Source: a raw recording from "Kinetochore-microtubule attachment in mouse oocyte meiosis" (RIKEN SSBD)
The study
The authors ask how the stability of kinetochore-microtubule attachments is regulated in space and time during meiosis I in mouse oocytes, looking at Aurora B/C kinase, the phosphatase PP2A-B56, BubR1, Cdk1 and bivalent stretching.

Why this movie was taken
It is one of a set of raw recordings of oocytes expressing mNeonGreen-Nsl1, PP2A-B56ε-mNeonGreen or PP2A-B56ε-mNeonGreen-Nsl1. Nsl1 is a kinetochore protein, so the last fusion was presumably made to place the phosphatase at kinetochores (inferred). Which one this oocyte had is not recorded; the file name lists two Nsl1 fusions. Left panel: green is the fusion, magenta is H2B-mCherry (chromosomes), confocal maximum projection of 17 planes 1.5 µm apart. Right panel: transmitted light, middle plane only. Field 30 µm; 60 frames about 15.1 min apart, 0 to 891.3 min from the first frame. The stage at the start is not recorded, and no treatment is stated. Projection hides depth; whole-field jumps are probably re-centring. Images are smoothed, gamma 0.8, with fixed contrast per channel, so a weak channel may show mostly background; bleaching is uncorrected.

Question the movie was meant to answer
In an oocyte expressing one of these fusions, how do the chromosomes behave over time, and where and when is the green signal seen?

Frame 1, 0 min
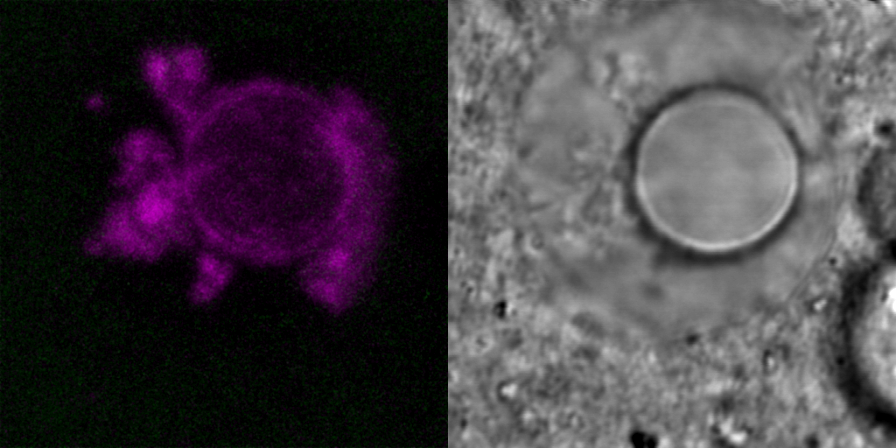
This mouse oocyte is still in prophase I, its nucleus (the germinal vesicle) intact and its chromosomes not yet condensed into separate bivalents. The transmitted-light plane shows a smooth nucleoplasm about 20 µm wide, set off from the granular cytoplasm and holding one large round nucleolus. H2B-mCherry chromatin forms a rim around that nucleolus, with brighter clumps attached to it, probably chromocentres of clustered pericentromeric heterochromatin. This resembles the "surrounded nucleolus" arrangement which, in other work, marks oocytes competent to resume meiosis.

When Cdk1 activity rises, such oocytes normally break down the germinal vesicle, condense 20 bivalents and assemble a spindle without centrioles. Kinetochores, which include Nsl1 in the Mis12 complex, then capture microtubules. Aurora B/C phosphorylation destabilises these attachments, allowing errors to be corrected, while PP2A-B56, recruited through BubR1, opposes it. Stable attachment to opposite poles stretches each bivalent before homologues separate at anaphase I, usually with polar body extrusion.

The fusion probably reports either kinetochores alone or phosphatase, perhaps placed there, so the experiment can ask whether tilting this balance changes alignment and segregation. No fusion signal yet stands above background. Other oocytes of the same set already carry fusion foci on chromatin inside the intact germinal vesicle, so low expression here, or a fusion that does not mark kinetochores this early, is more likely than a general absence of loading.

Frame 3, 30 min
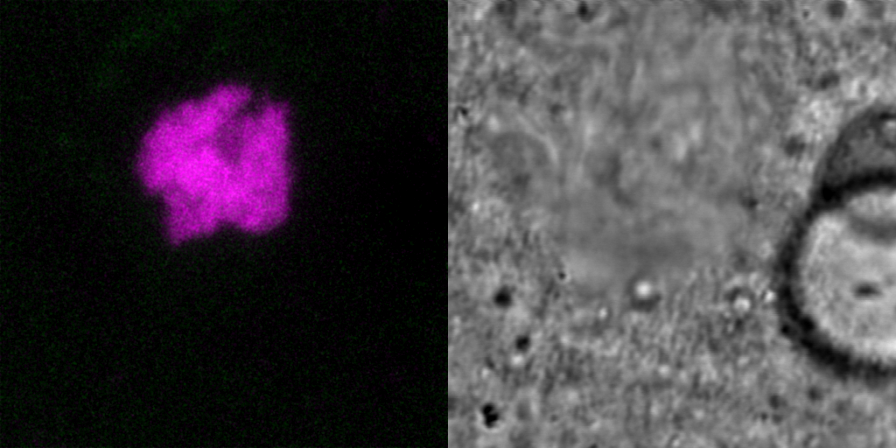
The oocyte has resumed meiosis: its germinal vesicle breaks down between 15 and 30 min, so at the start it had probably already left arrest. By 15 min the nucleolus has shrunk from about 11 to 9 µm, and by 30 min it is gone along with the nuclear outline, as expected when rising Cdk1 activity disassembles both.

The fusion briefly fills the nucleus at 15 min, ending sharply at its edge, then falls to near background. It was therefore expressed but too dilute to see. Probably it was imported just before breakdown, then diluted into the far larger cytoplasm; entry through an already leaky envelope alone would explain its enrichment less well.

Freed from the nucleolar surface, the chromosomes gather into a dense mass about 10 µm wide, and H2B brightens as chromatin compacts. Individual bivalents cannot yet be resolved, and no kinetochore-like foci of the fusion are visible. A granule-poor region still marks the former nucleus.

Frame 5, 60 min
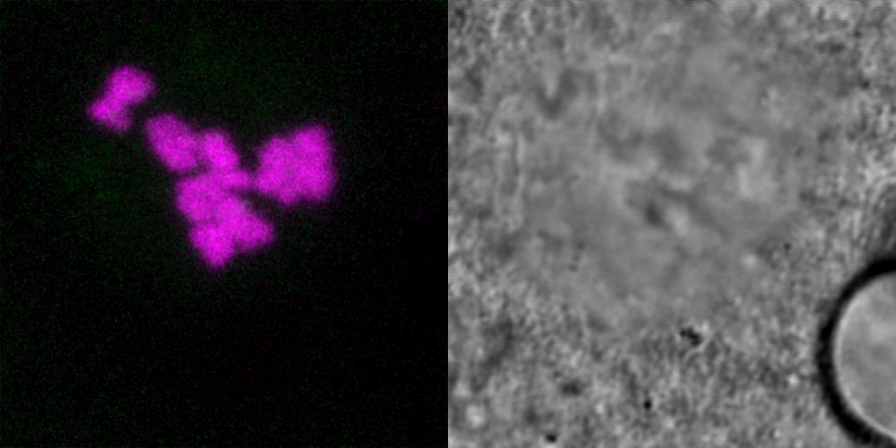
The chromosomes are resolving from one compact mass into separate bodies, as expected for an oocyte entering prometaphase I. The mass is deeply lobed by 45 min. By 60 min it has split into several groups spread over about 16 µm, with one dumbbell-shaped body about 4 µm long standing clear of the rest. That body could be one bivalent or two touching, since the projection merges overlapping chromosomes. The sharper outlines suggest continued condensation and loss of contacts between neighbours.

Condensation alone would not spread them outward, so newly assembling microtubules are probably pushing them apart. In other mouse oocyte work, microtubules nucleated by acentriolar organising centres and around chromatin form a ball that carries bivalents to its surface. Microtubules are unlabelled here, but the granule-poor region persists around the chromosomes, leaving room for such a structure.

The fusion begins to show a few very faint spots on chromosomes, including more than one on the dumbbell-shaped body at 60 min. They are plausibly the first kinetochores to carry detectable fusion, though most chromosomes show none above the noise. Attachment state cannot be judged, and alignment has not begun.

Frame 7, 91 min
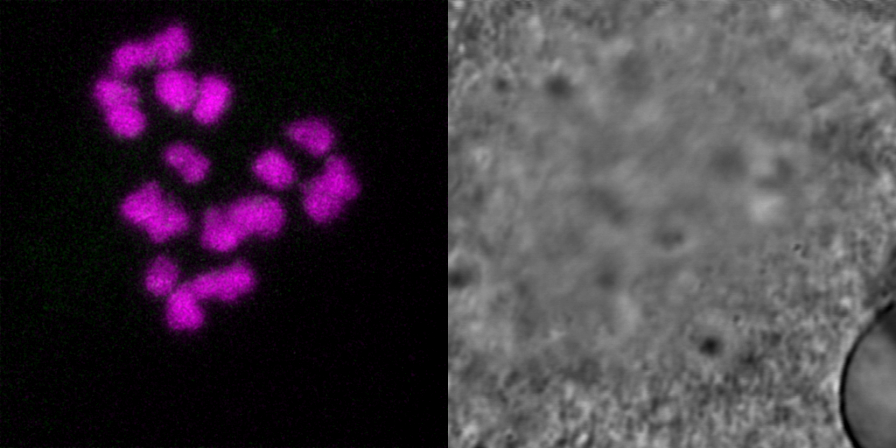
The oocyte is now in prometaphase I, with its bivalents individualised and dispersed. By 76 min the clusters have broken into knobbly groups around a nearly chromosome-free gap. By 91 min they have loosened into about a dozen separate bodies spread over roughly 20 µm. Isolated bodies are only about 2.5-3.5 µm long, and with several multi-lobed ones this fits 20 partly overlapping bivalents. The separation is too early and too disordered to be homologue segregation.

The continued outward movement strengthens the case for a growing microtubule ball pushing chromosomes toward its surface. The clear space between groups and the still granule-poor surroundings fit this, although projection hides the true arrangement in depth. In other work, this stage exposes kinetochores to microtubules before stable end-on attachments form. Here the bivalents share no axis or plate and show no obvious stretching, so sustained bipolar tension is unlikely.

The kinetochores are becoming visible: faint but discrete fusion foci now sit on most chromosome bodies, well above the noise outside them. They are still too dim and too crowded to be sorted into homologous pairs.

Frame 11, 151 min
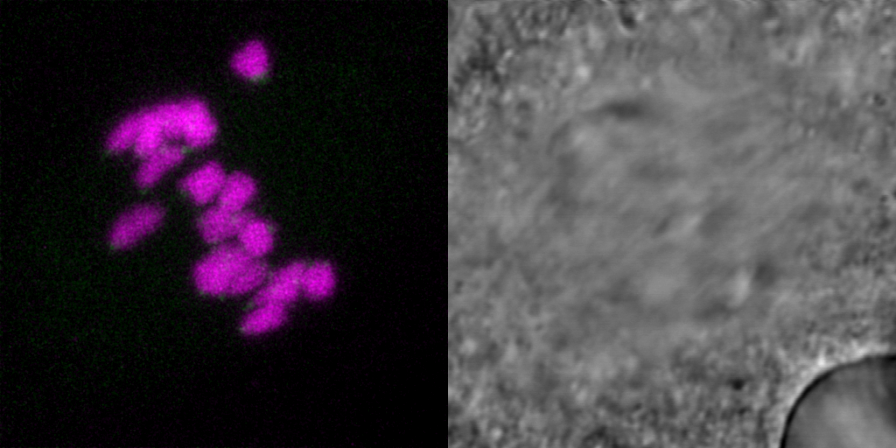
The oocyte is becoming bipolar: its bivalents pass from a scattered array into an arc around a central gap by 121-136 min, then into a band about 19 µm long by 151 min. This resembles the prometaphase belt known from other mouse oocyte work (PMC12457643), in which chromosomes congress along the spindle surface to the rim of the future equator. Rotation or projection of a ring seen more edge-on could contribute to the sudden narrowing.

Spindle assembly is supported by fine striations in the granule-poor region, running across the band, probably along microtubules. Several bivalents point the same way, and one is about 4 µm long and 2 µm wide, suggesting the first bipolar pulling, although stretching is still modest. Alignment is incomplete: one bivalent lies about 5 µm outside the band and another lies on the opposite side.

The fusion now marks most bivalents with small foci at their tips and edges. Between three and four dozen can be picked out from 121 min, close to the 40 homologous kinetochores expected of 20 bivalents, so a kinetochore location is well supported. The foci remain faint, and crowding prevents most from being paired, so they do not show which attachments are bipolar or stable.

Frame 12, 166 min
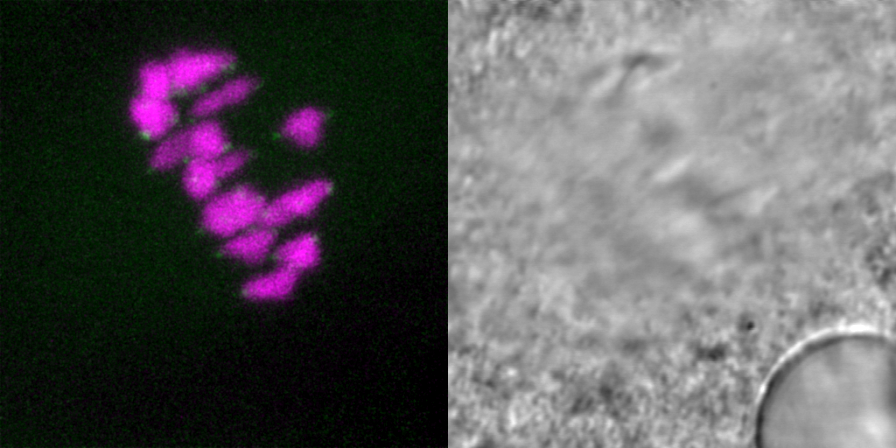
The spindle is now probably pulling many bivalents toward both poles, so biorientation is clearer than at 151 min. Several bivalents have become slender and lie along a common axis across the band. Two reach about 5 µm long, one of them only about 1.6 µm wide, although touching neighbours could exaggerate some lengths.

The fusion forms clearer foci at bivalent tips, supporting the kinetochore reading. The outlying bivalent carries one at each end, about 3.8 µm apart and just beyond the main chromatin mass, as expected if opposing microtubules pull the homologous kinetochores apart. The whole frame is brighter here, transmitted light included, so neither the stronger foci nor the higher diffuse signal shows new recruitment or expression. The foci show location, not attachment stability.

Congression remains incomplete: this bivalent lies about 6 µm from the band, and others are staggered along the spindle axis. No separate bivalent remains on the opposite side, so that one may have joined the band.

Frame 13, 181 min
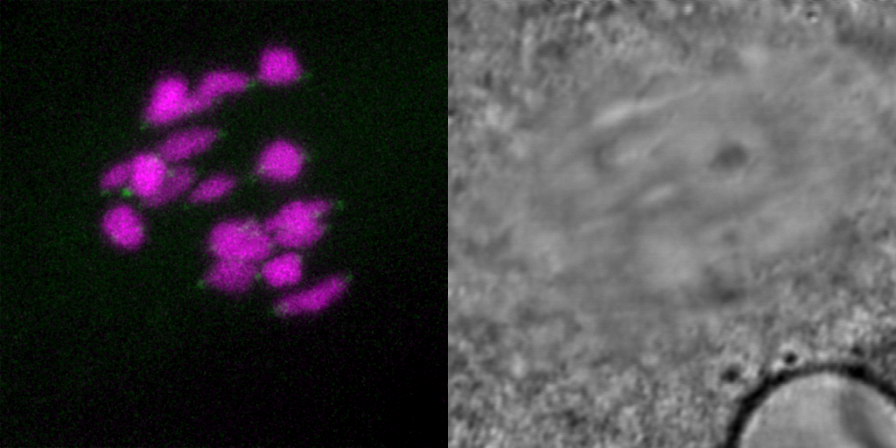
The bivalents have not settled at the spindle equator. Instead, they have spread along the spindle axis from about 9 to 14 µm, counting the outlier. At this sampling interval their individual paths cannot be followed, but such scattering suggests kinetochores are still exchanging or losing attachments. In other mouse oocyte work, repeated correction by Aurora B/C is common at this stage, before PP2A-B56 stabilises attachments.

Several bivalents now look compact and round, so the stretching at 166 min was not a uniform or steady state; they may have lost tension or turned end-on. A tilted belt could add to the spread, but slender bivalents still lie in the image plane, parallel to fine striations in an elongated, granule-poor spindle region.

Fusion foci still mark tips. The probable outlier keeps an opposed pair about 3.9 µm apart, barely changed, so it may be bioriented while off-centre. The foci have not clearly brightened, giving no sign of further recruitment.

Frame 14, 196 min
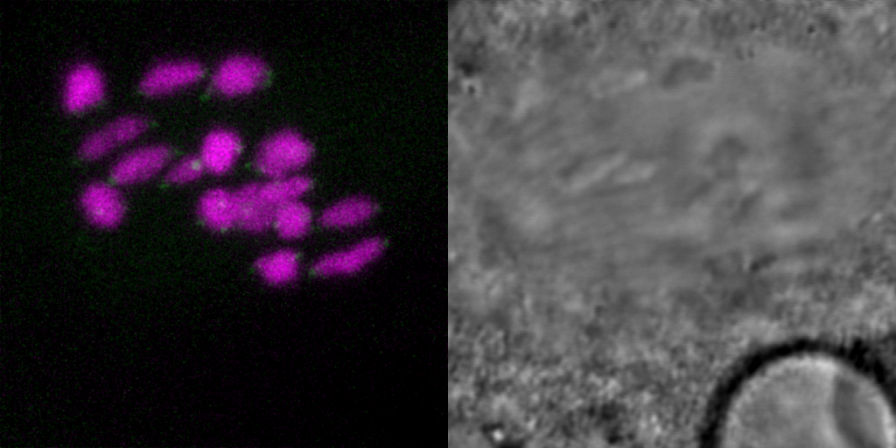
Many bivalents now look bioriented, yet they still fail to gather at the spindle equator, so pulling toward both poles and alignment are out of step in this oocyte. More bivalents stand apart as slender bodies 4-5 µm long, nearly parallel to each other and to the spindle striations. Several carry opposed fusion foci about 4.5-6 µm apart, wider than the outlier's 3.9 µm pair at 181 min, which suggests stronger stretching where both homologous kinetochores are attached.

Their centres are nonetheless spread over about 15 µm of the spindle axis, slightly more than before. Probably many attachments bear tension but are still being exchanged, or the forces that centre bivalents remain unbalanced; projection of a tilted belt could exaggerate the scatter. Some round bivalents have foci on opposite sides, whereas others show one over the chromatin, as expected if they point partly along the viewing axis.

The foci remain about equally faint, with no evident new recruitment.

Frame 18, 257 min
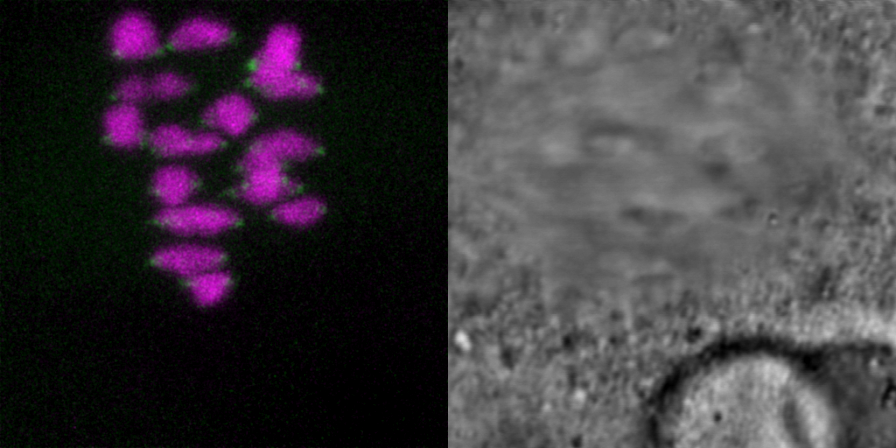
The spindle is keeping many bivalents under opposing pull while centring them only partially, so the oocyte remains in prometaphase I. Their centres now span about 12 µm of the spindle axis, down from 15 µm, but they form two staggered groups rather than one equatorial plate. This modest narrowing suggests that misplaced bivalents are moving inward as attachments adjust, although a change in tilt could contribute.

Between 227 and 242 min the bivalents and transmitted-light striations turn together by roughly 15-20°, as expected if the whole spindle reorients.

Many bivalents stay slender and parallel. The longest isolated one has opposed fusion foci about 5.7 µm apart, within the earlier range, so stretching persists without clearly increasing. Another is about 5 µm long with a narrow waist, possibly homologues pulled apart around a chiasma, though two overlapping bivalents could look similar. No homologue separation is visible.

The kinetochores are accumulating fusion: their foci are about 60% brighter than at 196 min, while H2B does not brighten and the surrounding cytoplasm hardly changes. Better optics would have raised all of these, and the gain is shared by many foci, so merging neighbours alone cannot explain it. A fainter haze of fusion also begins to rise over the chromatin. Binding more fusion does not by itself show that attachments are more stable.

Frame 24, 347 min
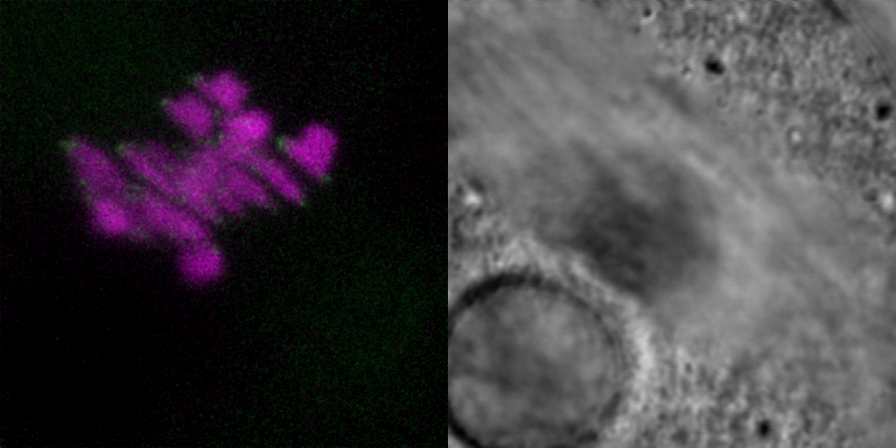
The spindle is gathering the bivalents into a more compact array, moving the oocyte toward metaphase I, though not yet into a clean plate. Packing is gradual: centres now span about 10 µm of the spindle axis, and the belt shortens from about 20 µm at 272 min to 17 µm at 302 min and 15 µm at 347 min. A two-lobed outlier with opposed fusion foci at 287 min partly joins the group by 302 min and is no longer separate by 317 min, consistent with congression while bioriented.

From about 272 min, bivalents and striations turn together by about 40°, roughly half of it after 302 min, so the whole spindle reorients. By 347 min many bivalents are slender and parallel, one about 6 µm long and just over 1 µm wide, suggesting stronger tension. Longer streaks may be overlapping neighbours. No homologue separation is evident, and several rounder bivalents remain peripheral.

Fusion foci hold their raised brightness to 332 min, and the haze over chromatin strengthens without a matching rise in the cytoplasm, so the chromosomes as a whole are enriched in fusion. The foci weaken by about 40% at 347 min; H2B dims too, and a blurred droplet now lies close to the spindle, so optical loss is likelier than kinetochore release.

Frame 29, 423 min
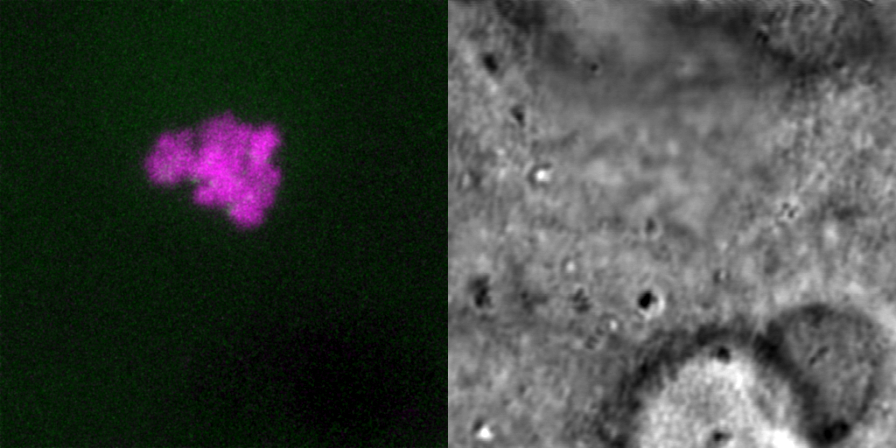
The oocyte has gone through anaphase I, about 5.5 h after germinal vesicle breakdown and without first forming a clean plate. At 363 min the array stretches along the spindle axis into bodies scattered over more than 20 µm, some only about 2 µm across and plausibly separated homologues, while others 4-5 µm long look still joined. At 378 min a single chromosome, probably lagging, lies between the main group and a cleft at the cell edge. By 393-408 min one compact set remains, with about half the H2B signal present before anaphase, as expected if half the chromatin left with the sister set. That set is out of view, so polar body extrusion is likely but unconfirmed.

This oocyte therefore divided despite misalignment. In other mouse oocyte work the checkpoint tolerates misaligned bivalents (PMC3898714), so unusually stable attachments are not required to explain it.

The compact phase fits interkinesis, which lasts about 40 min in other mouse oocytes (PMC6680117), and by 423 min the set is broader and lobed.

Kinetochore foci fade through anaphase and are lost in the noise at 393-408 min, although H2B is bright, then reappear as small spots by 423 min. Close packing may hide them, but temporary loss of fusion is also possible. The intense streak and patch near the edge are too extensive for kinetochores, perhaps autofluorescent material.

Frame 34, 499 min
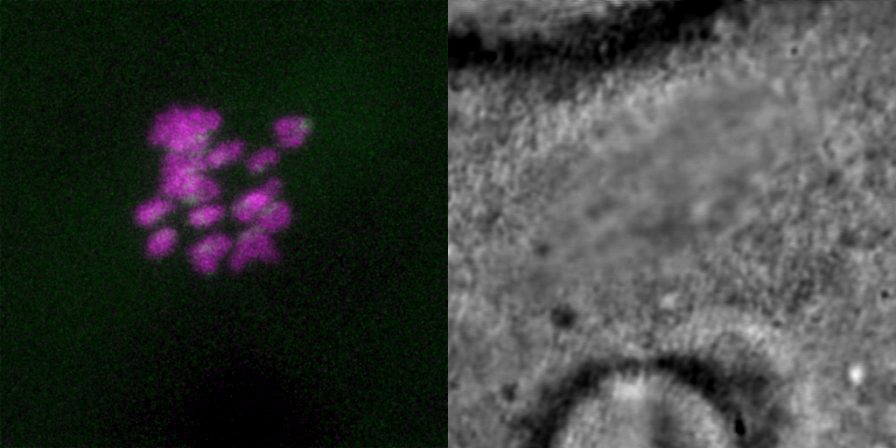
The oocyte is probably building its meiosis II spindle, repeating in about an hour the scattering and partial gathering of prometaphase I. The compact set loosens at 438 min and breaks into separate chromosomes by 453 min. These reach about 26 µm apart at 468 min, then draw into an array about 12 µm across by 499 min. Prometaphase II takes about 70 min in other mouse oocytes, with chromosomes straying up to 15 µm from the centre (PMC6680117), so this excursion is normal. Isolated bodies are mostly 2-2.5 µm long, about half a stretched bivalent, which supports homologue separation and favours reorganisation over simple turning at 423 min. A few longer bodies could be touching dyads or unseparated bivalents.

An elongated, granule-poor region with faint striations surrounds them by 468 min. Its microtubules probably spread, then congress, the dyads. The outliers at both ends at 483 min have apparently moved inward, but no clean plate has formed.

The kinetochores have regained fusion: foci are distinct from 438 min, and at 468 min most separated bodies carry one or two, about as bright as early in prometaphase I. The chromatin as a whole also becomes more enriched over the cytoplasm. Close sister kinetochores may merge, so attachment remains unreadable. The intense oval near the cell edge at 453 min is too large for kinetochores; its identity remains uncertain.

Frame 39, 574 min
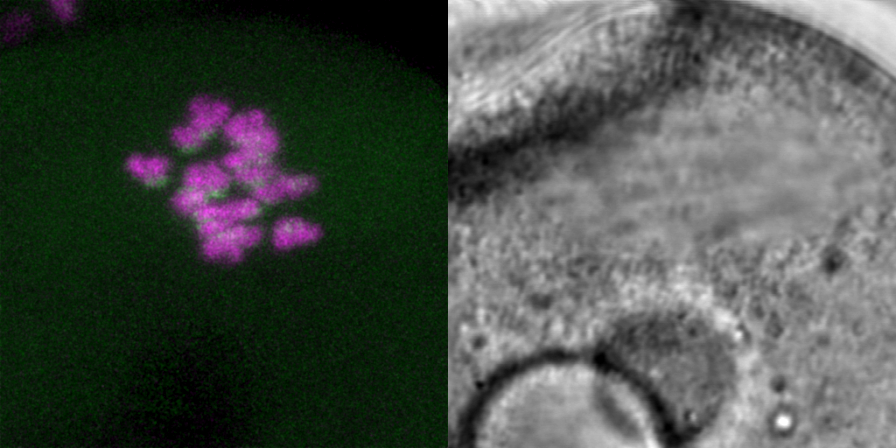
The oocyte holds a meiosis II spindle under reorganisation without bringing its chromosomes into a clean plate. Bodies form a tighter slanted band at 514 min, but by 529 min they spread to about 18 µm with one well outside, then contract to about 13 µm by 574 min, leaving outliers on both sides. Probably the dyads are still gaining and losing attachments; tilt or depth could contribute. From 529 min, bodies and transmitted-light striations turn together by roughly 10-20°, so the whole spindle reorients beneath the cell edge.

Many bodies lie parallel to the striations, suggesting biorientation, and no second separation is visible, as expected before metaphase II arrest. Some are 3-4 µm long, so touching or unseparated chromosomes remain possible.

H2B bodies appear across the cleft at 574 min, probably polar body chromatin, strengthening the case for extrusion. Fusion foci at chromosome edges and middles, plausibly kinetochores, strengthen modestly, and the chromatin-wide enrichment over the cytoplasm keeps rising while H2B changes little, so chromosomes are probably still gaining fusion. The intense patch near the cell edge at 529-544 min again looks unrelated.

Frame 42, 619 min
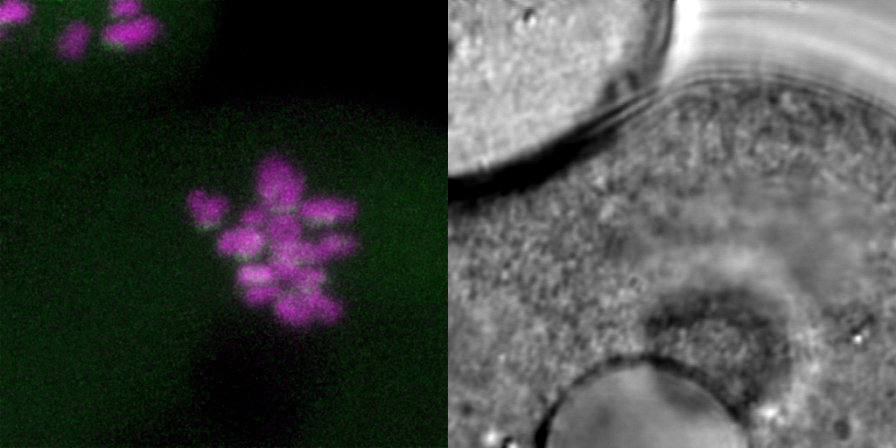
The oocyte has clearly extruded a first polar body: a rounded cell with its own membrane now abuts the cortex and holds at least three separate, still condensed H2B bodies. These came into view at 604-619 min, probably because turning or refocusing exposed them rather than because extrusion happened now. Diffuse fusion protein is present in both cells, and at 619 min the polar body chromatin also carries bright fusion spots, so its kinetochores probably still bind the fusion. This settles the earlier doubt about meiosis I division, but not whether every homologue segregated correctly.

In the oocyte, the meiosis II chromosomes remain condensed and loosely gathered, and have not formed a plate. The array shifts in shape but stays about 11-13 µm across. One outlier on the polar body side persists, while the opposite outlier is no longer separate by 604 min, probably through congression or overlap. Many bodies stay parallel, so biorientation without full alignment remains plausible. The granule-poor region shrinks in the middle plane, so the spindle has probably tilted or shifted in depth.

Fusion foci at chromosome edges and middles fit sister kinetochores, without clear further accumulation in this interval. No sister separation is visible.

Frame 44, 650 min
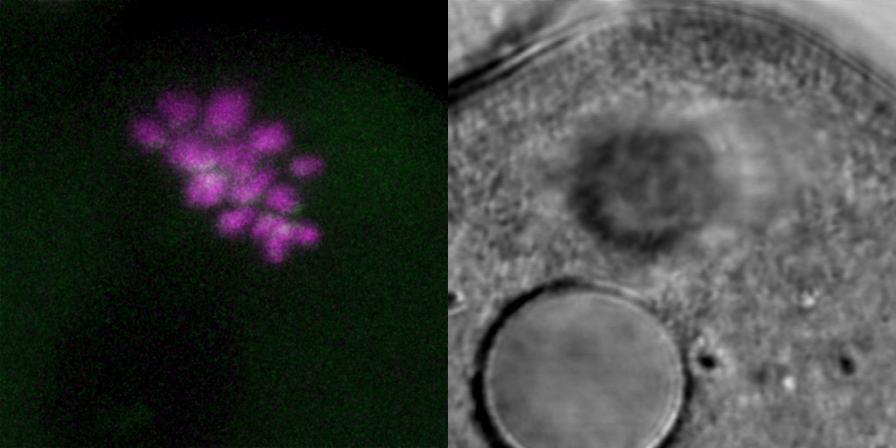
The oocyte is still in meiosis II, and its chromosomes have regrouped into something more like a metaphase belt without becoming a clean plate. The loose cluster, about 11-12 µm across at 619 min, becomes a slanted band about 14 µm long and 7-8 µm wide by 650 min. The polar body-side outlier is no longer isolated and probably joins the band's end. Congression could explain this, but a turning spindle showing its equator more edge-on would look similar. Many bodies now appear rounder, about 2 µm across, and less parallel, which favours some change in orientation. The array stays about 5 µm beneath the cortex, and no sister separation is visible.

A smooth sphere about 13 µm wide excludes diffuse fusion protein, so it is probably an injected oil droplet or a vacuole. A blurred companion overlaps the chromosomes, probably at another depth, and makes the spindle hard to read.

The fusion stays more than twice as bright over the chromosomes as in the cytoplasm beside them, so it is still enriched there. Its foci look about half as bright as at 619 min, but the overlying droplet also blurs H2B, so this is probably optical rather than release from kinetochores.

